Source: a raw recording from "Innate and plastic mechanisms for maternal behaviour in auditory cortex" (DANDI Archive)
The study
The authors image calcium in excitatory or inhibitory neurons of the auditory cortex of female mice while playing pure tones, pup distress calls, or calls morphed to be faster or slower. They ask how much of the cortex's sensitivity to pup calls is innate, and how pup experience and oxytocin shape it.

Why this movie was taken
It is one of many recordings made to compare call responses before and after co-housing. Mouse NV36 (C57BL/6), a virgin female co-housed with a mother and litter, was imaged in vivo 48 h after first retrieving pups; the notes call this a new region (R3). Tempo-morphed calls (changed interval between syllables) were played; the session name includes call 71b, listed as a prototype, but sound times are not stored. One grey two-photon panel shows excitatory neurons; a cell brightens as calcium rises with firing. The indicator's name and the scale are not recorded. The clip lasts 59.14 s (232 frames, about 3.9 per s), from raw frames 1698-1931 of 2020. A 3-frame running mean (0.8 s) and slight smoothing blur fast events; contrast is fixed; motion and bleaching are uncorrected. It was not chosen for its content and may be uneventful.

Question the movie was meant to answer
Which excitatory neurons, if any, change brightness during playback of tempo-morphed calls, and when?

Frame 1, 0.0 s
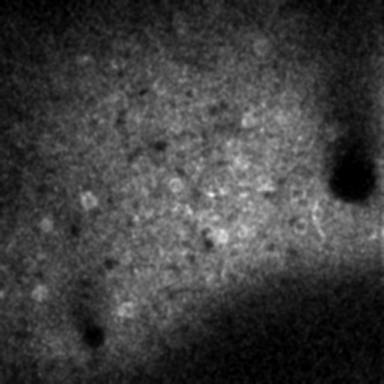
The excitatory neurons of this auditory cortex sit in a dense mesh of axons and dendrites, the neuropil, whose indicator gives the diffuse glow between cell bodies. Sound-driven input reaches them through the thalamus and from neighbouring cortical cells. When a neuron spikes, calcium enters through voltage-gated channels, binds the indicator and brightens the soma, then is pumped out more slowly, so brief firing leaves a longer flash. In mouse auditory cortex generally, excitatory responses are often sparse because local inhibition restrains them. Here the test is whether any cells in a recently co-housed virgin female respond to pup calls with altered syllable timing, a feature that pup experience may retune.

At this moment most neurons appear to be near baseline, barely brighter than the neuropil. Several somata show a bright rim around a dimmer centre, as expected when the indicator stays in the cytoplasm and out of the nucleus. One more filled soma near the centre and a few toward the edge stand out, but a single frame cannot separate recent firing from strong expression. A thin bright process, probably a dendrite, runs near the large dark round profile, likely a blood vessel. The broad dark area probably lies under a surface vessel that blocks light.

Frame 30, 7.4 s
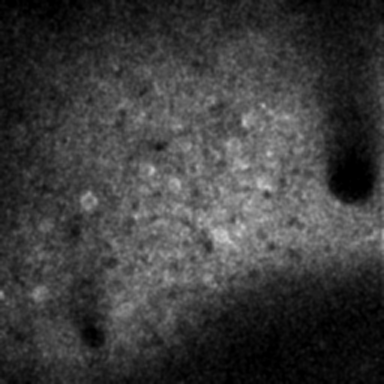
Individual neurons fire in brief, scattered episodes while most of the population stays near baseline. The clearest is a soma beside the faint ring-shaped neuron left of centre: indistinct from the neuropil at 4.9 s, bright-rimmed at 6.1-6.4 s and already fading now. That fits a short spike burst, with calcium then being cleared. The stronger ring-shaped neuron farther left flashed earlier, from 3.8 to 4.6 s, returning to its resting outline. A cell cut by the left edge flared first, from 1.5 s, and declined over about three seconds, so the three did not fire together.

Short, thin segments near the filled central soma lit up at 1.3 s and had mostly faded by 2.6 s, probably calcium entering dendrites or axons whose somata may lie outside this plane. The bright process near the vessel also vanished by 1.3 s, so it was probably transiently active, though a slight focus shift could contribute. The filled soma stayed bright throughout, favouring strong expression or sustained activity over one brief response. Without sound times, call-evoked and spontaneous firing cannot be separated.

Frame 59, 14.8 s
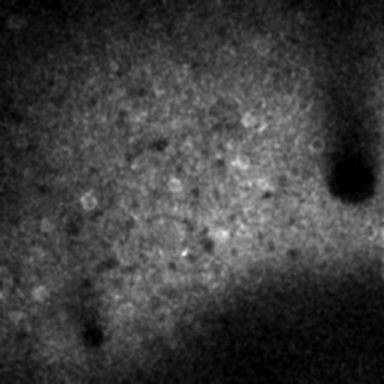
Excitatory neurons keep firing in brief episodes, but several well-separated cells now brighten together, twice. At 9.9-10.5 s one soma near the lower left and another toward the upper right stand out as bright rings, and the cell cut by the left edge flares again; all three have faded by about 12 s. At 12.7-13.3 s the upper-right soma rises again, together with a soma in the far upper-left corner and a short rod below the filled central soma. Shared input, perhaps a call, could align each group, but so could chance or a change in brain state. The tissue landmarks stay steady here, so a focus shift is an unlikely cause.

A short process beside another soma in the upper right is lit by 9.2 s, dims by 12.2 s and flares again with the second group, suggesting repeated calcium entry into a dendrite or axon. That soma looks brightest around 11.0-11.3 s, out of step with the process, so the two probably belong to different cells. The neuron that fired near 6.4 s has returned to baseline, supporting a short burst, and the filled central soma remains bright.

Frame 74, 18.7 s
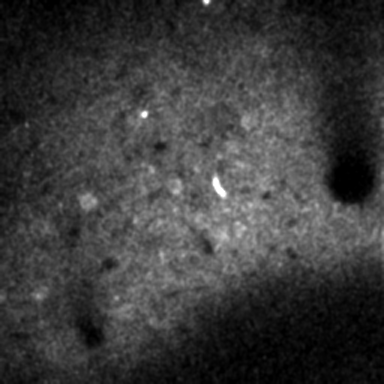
Several neuronal compartments become active within about two seconds, the strongest calcium events so far. The left-of-centre neuron that fired near 6.4 s fires again: it begins brightening at 16.9 s, is a strong ring at 17.4-17.9 s and has nearly faded by 18.7 s, fitting a second short spike burst about 11 s after its first, with silence between. A compact spot above it lights by 17.4 s, and a process to its right appears as two beads at 17.9 s, then as one continuous curved segment at 18.7 s. Another spot is bright at the upper edge.

The beads and segment are probably a dendrite with strong calcium entry, perhaps from a dendritic spike or backpropagating action potentials; its soma is not identifiable. The clustered timing could reflect a call or a change in brain state, but the onsets are staggered and most somata stay quiet.

By 18.7 s the ring-shaped neuron on the left looks filled and the bright central soma has dimmed, suggesting a focus shift. That could have joined the beads, but the earlier onsets precede it. The central soma's changes therefore need not reflect firing.

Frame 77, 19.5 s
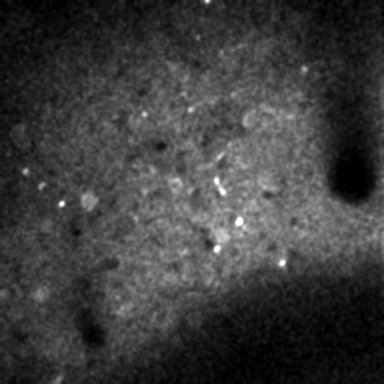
Calcium now rises in a set of small, scattered compartments while the somata stay largely quiet. Two clusters begin as faint points at 18.9 s and are clear by 19.2 s: three spots around and below the filled central soma, and a row of three beside the ring-shaped neuron on the left. By 19.5 s more have joined, including one near the upper right. Their compact shape suggests dendrites crossing the plane, probably branches of one or a few neurons whose somata lie outside it. Near-synchronous entry across distant branches would fit backpropagating spikes or a dendritic calcium spike, though shared input to separate cells is equally possible.

The earlier curved segment dims and separates into two beads again, and the compact spot above it fades, as expected if calcium is being cleared. However, soma outlines and vessel profiles also change, so a continuing focus shift may reveal or hide some processes. Without sound times, this burst cannot be assigned to a call.

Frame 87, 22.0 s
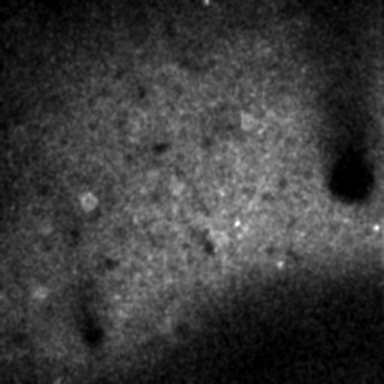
The scattered compartments are returning toward baseline, as expected when calcium entry stops and pumps clear the ion. The row of three beside the left-hand neuron dims in step from about 20.0 s and is almost gone by 21.2 s, so these spots probably share a parent neuron or a common drive. The upper-right spot rises a fraction of a second after that row but peaks and fades almost with it, near 19.9 s, so one neuron supplying both, or one shared drive, stays possible.

The compartment beside the central soma decays more slowly: it holds a bright plateau until about 21.4 s and is still visible at 22.0 s, perhaps through a larger calcium load or further spikes. A fresh spot has appeared at the right edge. No soma flashes strongly, so the source cells probably lie outside this plane.

The left-hand neuron looks ring-like again while the upper-right soma looks more filled. Continuing focus drift could cause both and may hasten some of the fading.

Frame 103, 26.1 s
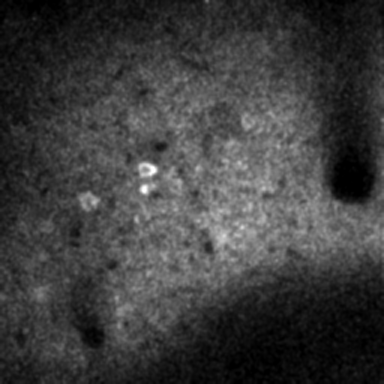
Two neighbouring excitatory compartments have fired in sequence, giving one of the strongest local events so far. Just left of a faint ring-shaped soma, a compact structure is bright by 24.8 s, becomes larger and two-lobed at 25.3 s, and shrinks to a spot by 26.1 s. By then the soma directly above it, indistinct at 25.3 s, has become a bright ring, so calcium has risen quickly in its cytoplasm, probably from a spike burst. This is the same left-of-centre neuron that fired near 6.4 and 17.6 s, now in its third burst. Gaps of about 11 and 9 s between bursts, with silence in between, suggest a recurring drive, which playback or a slow brain rhythm could supply.

Nearby dark profiles barely move, ruling out one cell shifting sideways. The lag between the two onsets, a little over a second, is too long for a spike to spread between a soma and its own dendrite, so these are probably two cells, the lower one perhaps cut at its edge or through a thick dendrite. The lower structure was silent at the two earlier bursts, so the neuron does not need it in order to fire. The earlier scattered compartments had faded by 23.3 s, and most somata stay quiet.

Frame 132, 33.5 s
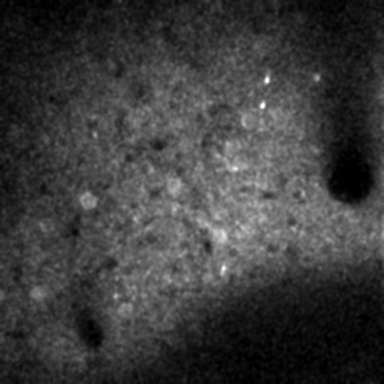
Firing passes from a few somata to scattered thin processes, while most of the population stays quiet. The upper, left-of-centre neuron peaks at 26.5-26.8 s and is still bright at 27.4 s, after its lower partner has faded, supporting two separate cells; by 28.7 s it too has faded. An elongated structure just to its right flashes weakly at 26.8 s, and the soma near the lower-left vessel flashes as a strong ring at 27.3 s and is faint by 28.7 s, fitting short spike bursts. All three peak within a second, so shared drive is possible.

Paired compartments follow: one pair at the left edge at 28.7 s, then another above the left-hand neuron at 31.0 s that dims in step by 33.5 s, suggesting a shared parent or drive. A ring-shaped soma right of centre, previously hidden in the neuropil, becomes visible by about 32 s and weakens by 33.5 s, through moderate firing or a small focus shift. At 32.3 s a long process lights up, leading toward the filled central soma. It could be that cell's dendrite, but the soma hardly brightens and a focus shift could expose it. A rod below the soma is brightest near 32.9 s, and a new upper-right group appears by 33.5 s. This staggered turnover gives no clear population response to a call.

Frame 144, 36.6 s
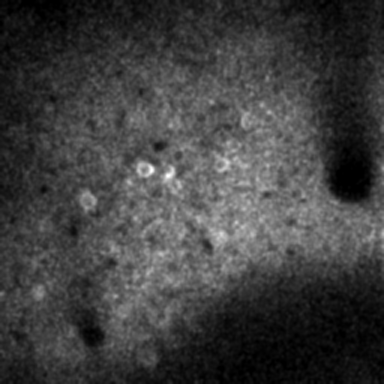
The left-of-centre neuron fires its fourth burst on the same slow schedule, this time after strong activity in a neighbour. Its soma, indistinct at 36.1 s, is now a vivid ring, about 10.5 s after the onset of its last burst; the earlier ones began near 6, 17 and 26 s. Four bursts spaced 9-11 s apart, with silence between, favour a recurring drive over chance. Playback is a natural candidate, though a slow brain rhythm could look the same.

Beforehand the elongated structure to its right, absent at 34.1 s, is bright by 34.6 s and brightest around 35.6-36.1 s. This sustained rise fits a train of spikes adding calcium faster than it is cleared. By 36.6 s it is dimming into a curved rim, so it is probably a soma cut near its edge. The tissue shifts briefly near 34.7 s, but the structure stays bright once landmarks recover, so firing is the better explanation. The two onsets are about two seconds apart here, whereas at 26.8 s this partner flashed just after the left neuron and at the first two bursts it was silent, so it is unlikely to be what triggers the left cell.

The upper-right spots peak near 33.8 s and fade roughly together by 36.1 s, suggesting one parent neuron or a common drive. Most somata remain quiet, giving no clear population response.

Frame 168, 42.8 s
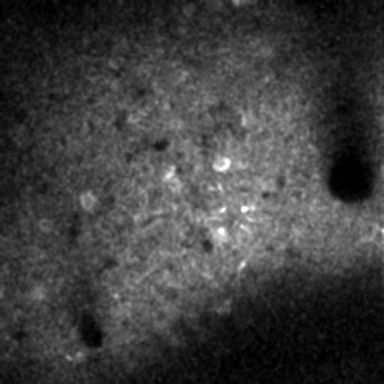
The left neuron of the active pair reaches the strongest somatic calcium signal so far, then quickly recovers. Its ring becomes a saturated disc by 37.6 s, shrinks to a weaker rim by 38.7 s and is nearly gone by 39.7 s. This fits more spikes adding calcium, followed by clearance; the filled centre may reflect display saturation or a focus change rather than nuclear calcium. Its partner dims meanwhile, then regains a bright patch by 42.8 s, suggesting renewed firing.

Activity then shifts to a ring-shaped soma farther right, which strengthens from 40.7 s, and to compartments around the filled central soma. Two compact spots are clear by 41.7 s, and several more, with short segments, by 42.8 s. These are probably dendrites or axons. Some could belong to the ring-shaped neuron, but a thin segment right of the central soma already shows at 39.7 s, before that ring brightens, so its backpropagating spikes cannot easily explain them all. Shared input, perhaps a call, is possible, as is a focus shift; most somata stay quiet.

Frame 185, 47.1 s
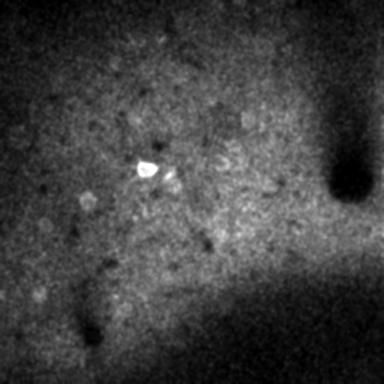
The left-of-centre neuron bursts for the fifth time, about 10 s after its last onset, and its elongated neighbour again fires first. The right-hand partner brightens strongly by 45.1 s, peaks near 45.6 s and is fading by 46.3 s; the left neuron, indistinct at 46.3 s, is saturated by 47.1 s, fitting a strong spike burst. The two-second order repeats that of 34-37 s, but the left neuron kept the same schedule at 6, 17 and 26 s without such a lead. A recurring drive to the left cell therefore explains its timing better than coupling from the partner, and playback is a plausible source that sound times would have to confirm.

A thin process leaves the right partner at its peak and fades with it, probably its own dendrite filling with calcium, which supports reading this structure as a neuron cut near its edge. A compact structure near the upper edge of the field flashes with the partner, from about 44.6 to 46 s, probably a process of another cell.

Beforehand, the compartments around the central soma mostly peak together at 43.5 s and largely fade by 45.1 s, suggesting a shared parent or drive. The ring-shaped neuron weakens more gradually. Most other somata stay quiet.

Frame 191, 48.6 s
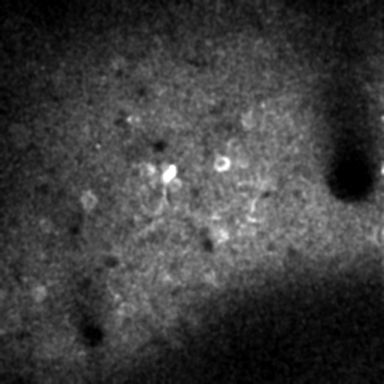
The local group hands activity on: the left neuron of the pair clears its calcium within about a second, while its elongated partner and the ring-shaped neuron farther right both start rising near 47.6 s. The partner is saturated by about 48.1 s, so it is firing again only two seconds after its last peak, and the ring keeps strengthening to 48.6 s, probably through repeated spikes.

A process descends from the partner by 48.1 s and by 48.6 s bends into a longer oblique segment. Its second appearance with this soma strengthens its reading as the cell's own dendrite. Backpropagating spikes travel in milliseconds, so the slow reveal probably reflects accumulating calcium or a small focus shift.

At 48.6 s, short segments light up around the filled central soma, as after the previous pair sequence. The ring now follows the left neuron's peak within about a second rather than several, so recurring shared drive fits better than a fixed-delay chain. Without sound times, it cannot be tied to a call.

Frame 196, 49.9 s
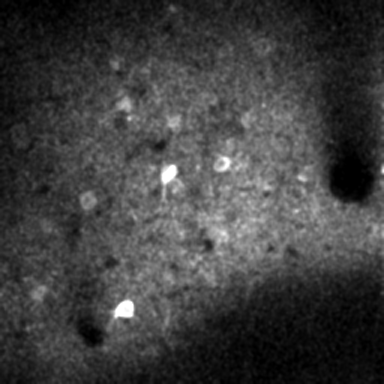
A distant excitatory neuron now joins the activity with one of the strongest somatic signals so far. The soma beside the lower-left vessel, a faint ring until 49.2 s, brightens at 49.4 s and is a saturated disc by 49.9 s, fitting a strong spike burst; frame averaging may have stretched an abrupt onset into this ramp. Its outline was already in the plane, so focus drift alone is unlikely to explain the rise. A tapered process toward the vessel is probably its proximal dendrite.

Two weaker somata, one upper left and one above the elongated partner, appear by 49.7 s, so shared drive is possible.

The partner stays saturated while its dendrite, continuous with the oblique segment by 49.2 s, fades from its far end. Thin branches clear calcium faster, having more membrane per volume, though drift could contribute. The segments around the central soma peak near 48.9-49.2 s and are largely gone by 49.9 s, before the new neuron peaks.

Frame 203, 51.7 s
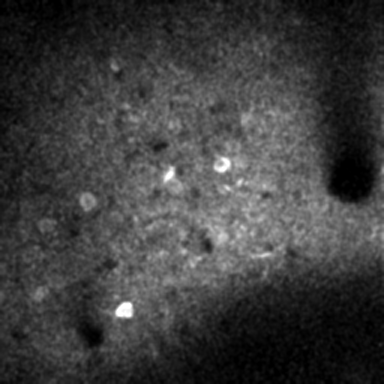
The strongly active excitatory neurons now diverge: two are clearing calcium at different speeds while a third stays loaded. The elongated partner shrinks from about 50.7 s to a narrow bright sliver, and its dendrite is already lost by then, fitting faster clearance in a thin branch than in the soma. The neuron by the lower-left vessel peaks near 50.2 s and, although its soma still looks saturated, its signal has already fallen by about a fifth and the saturated patch is shrinking. That is still far slower than its flash at 27.3 s, which was faint by 28.7 s, so it probably fired a longer burst. The ring-shaped neuron's rim stays strong and thickens slightly, suggesting continued spikes.

The weak upper-left soma fades by 50.7 s, so its activity was brief. Two short segments below the ring appear at 51.7 s, together with a longer process near the shadow edge, already faint at 51.5 s. These are probably dendrites or axons sharing a drive or parent. Their lag behind the ring's rise argues against that initial burst as their source, but changing dark profiles leave focus drift possible.

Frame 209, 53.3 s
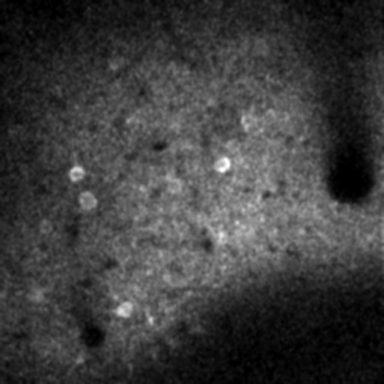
The neuron by the lower-left vessel keeps clearing its calcium just as another excitatory soma becomes active far from it. The vessel neuron's signal falls to half its peak by about 52.5 s and to a moderate rim by 53.3 s. This fits a burst that has ended or slowed, with pumps outpacing entry. The new soma, just above the left-hand neuron, is indistinct at 52.5 s, faint at 52.7 s and a bright ring by 53.0-53.3 s. It has been quiet until now, so this is a newly recruited cell. The left-hand neuron below it barely brightens, so the input is selective, or the coupling between them weak.

The ring-shaped neuron remains bright, probably through continued spiking. Its nearby segments and the elongated partner fade by 52.5 s, while fresh short segments appear beside the vessel neuron as it declines. They are probably other cells' processes, because its own dendrites should have lit during its burst. Neighbouring somata also look more ring-like, so focus drift may have hastened the partner's loss and exposed these segments.

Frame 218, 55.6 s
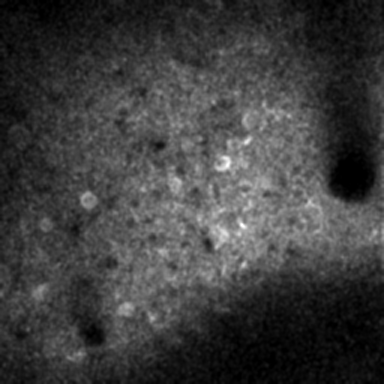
The firing of the soma above the left-hand neuron ends quickly: its bright ring is already faint at 53.8 s and gone by 54.3 s, fitting a short spike burst followed by clearance. The left-hand neuron below it stays visible throughout, so a focus shift is unlikely to explain the loss. The neuron by the lower-left vessel keeps dimming slowly, as expected after its longer burst.

The tissue moves at 54.0-54.6 s, blurring many landmarks and distorting the ring-shaped neuron. A compact process beside the vessel neuron peaks in just these frames and then fades, so movement may account for part of its flash. A short segment up and to the right of the ring appears during the movement but outlasts it; one beside the filled central soma and a curved process near the large vessel follow by 55.3 s. These are probably dendrites or axons, though a lasting change of plane could still expose all three.

The ring-shaped neuron stays visibly active but has lost about a third of its peak signal, so its calcium entry is probably slowing. Most somata stay quiet, so no population response to a call is evident.

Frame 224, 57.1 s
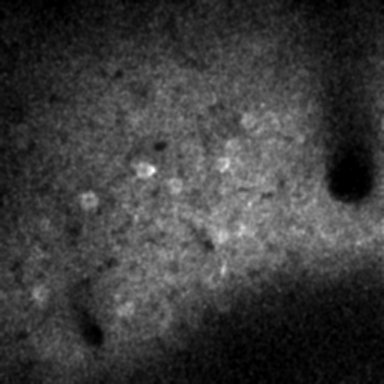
Calcium enters several separated thin processes almost together, then the left-of-centre neuron fires as they fade. From 55.8 s a long segment leading to the filled central soma, a short rod below it, two spots to its left and a curved process beneath the large vessel brighten; they are strongest at 56.1-56.3 s and mostly weak by 57.1 s. The long segment runs almost into the central soma, as at 32.3 s, so it is probably that cell's dendrite, though the soma itself brightens little. The shared time course suggests one burst in a branching neuron, or a drive common to several cells.

The left-of-centre soma, faint at 56.3 s, is bright by 57.1 s, probably from a spike burst. This is its sixth, about 10 s after its last onset, and its elongated partner stays silent, so the neuron keeps its schedule without that neighbour. Such regular bursts with nothing in between point to a recurring input, for which playback is the natural candidate. The ring-shaped neuron continues to dim, although changing vessel profiles and softer neuropil suggest that focus drift contributes.

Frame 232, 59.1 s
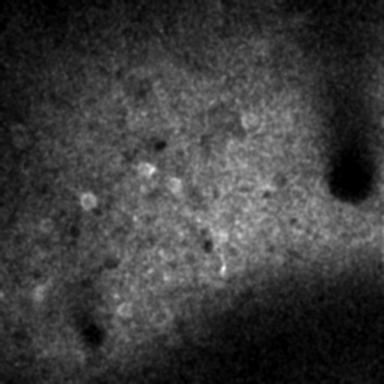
The left-of-centre excitatory neuron completes its sixth burst: its soma brightens to near saturation by 57.6-58.4 s, then falls to a moderate rim by 59.1 s. This fits repeated spikes adding calcium for about a second, followed by clearance at a pace like that of its earlier bursts. Its elongated partner stays dark throughout; only the faint ring-shaped soma below that partner sharpens at the end. The ring-shaped neuron farther right is almost lost by 58.1 s, probably ending its long active period.

The rod below the filled central soma disappears by 58.1 s and returns brightly at 58.9 s. Renewed calcium entry is possible, but the dark profile beside that soma becomes compact and other somata sharpen at the same moment, so refocusing probably contributes to the rod's return and to the sharper neighbour. The left-of-centre soma dims while the image sharpens, which favours real calcium clearance.

Over the minute, this neuron burst six times at intervals of 9-11 s while other cells fired irregularly and most stayed quiet. That regularity makes it the best candidate for a cell driven by the morphed calls; proof needs the sound times.

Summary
Excitatory neurons in this auditory cortex receive sound-driven input through the thalamus and from cortical neighbours. When they spike, calcium enters and brightens the indicator, then is cleared more slowly. Over the minute, a few cells fired at a time while most stayed near baseline.

One neuron left of centre stands out. It burst six times, peaking at 6.4, 17.6, 26.5, 37.2, 47.2 and 57.6 s, about 10.2 s apart on average, and was silent between. Other activity was irregular. Small groups of separated cells flashed together at 9.9-10.5 and 12.7-13.3 s. Scattered thin compartments, probably dendrites or axons, lit nearly together around 19.5 s while focus was shifting. The elongated neighbour to the right of the rhythmic cell was active mainly at 34-37 and 41-52 s, leading two of its bursts by about two seconds but absent or weak at the others. A ring-shaped neuron farther right was active from about 40 s to 57 s. The neuron by the lower-left vessel fired at 27.3 s and more strongly from 49.5 s. Focus drift complicates readings of faint or thin structures.

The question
The movie answers this in part. The left-of-centre neuron is the likeliest call-driven cell. In a second tempo-morph recording of the same mouse and the same field (rec_15980944), it again brightened six times, twice weakly, at the same step of a 40-frame (10.2 s) cycle counted from the start of each recording. All twelve rises in the two clips reached half height within a window of six frames, about 1.5 s. An internal rhythm would not be expected to line up with the start of two recordings, so a timed event in the session, most simply playback, probably drives it. Sound times are still needed to prove that, and a movement or arousal response to the sound is not excluded.

None of the other cells traced was clearly locked to this cycle: the elongated neighbour (34-37 and 41-52 s), the ring-shaped neuron (about 40-57 s), the vessel neuron (27.3 and 49.5-53.3 s) and the briefer flashes may be spontaneous or respond only to some calls. No population-wide response appeared. Such selectivity fits known auditory cortex, where responses are sparse and differ widely between neighbours (PMC5830453). The movie cannot show an effect of tempo or co-housing.

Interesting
1. The left-of-centre neuron responded in every cycle, but burst size varied about twofold here and about fivefold in the companion recording. The morphs may differ in how well they drive it, or brain state may scale the response. I am fairly confident of the locking and unsure of the cause of the variation; sorting bursts by the call played would test for tempo tuning.

2. Distant thin compartments lit almost together near 19.5 s while somata stayed quiet. They could be branches of out-of-plane neurons undergoing backpropagating or dendritic calcium spikes, or separate processes sharing input. I am fairly confident of the clustered timing, but unsure of the source because focus was shifting. Fast volumetric imaging with sparse labelling and a structural marker would trace parent cells.

3. Active durations differed widely: the rhythmic neuron's bursts fell to half within about 1.3 s of their peak, the vessel neuron's later event took more than two seconds, and the ring-shaped neuron stayed bright for about 16 s. This suggests variable burst length or sustained drive. I am moderately confident; targeted electrical recording during imaging would separate spiking from slow calcium clearance.

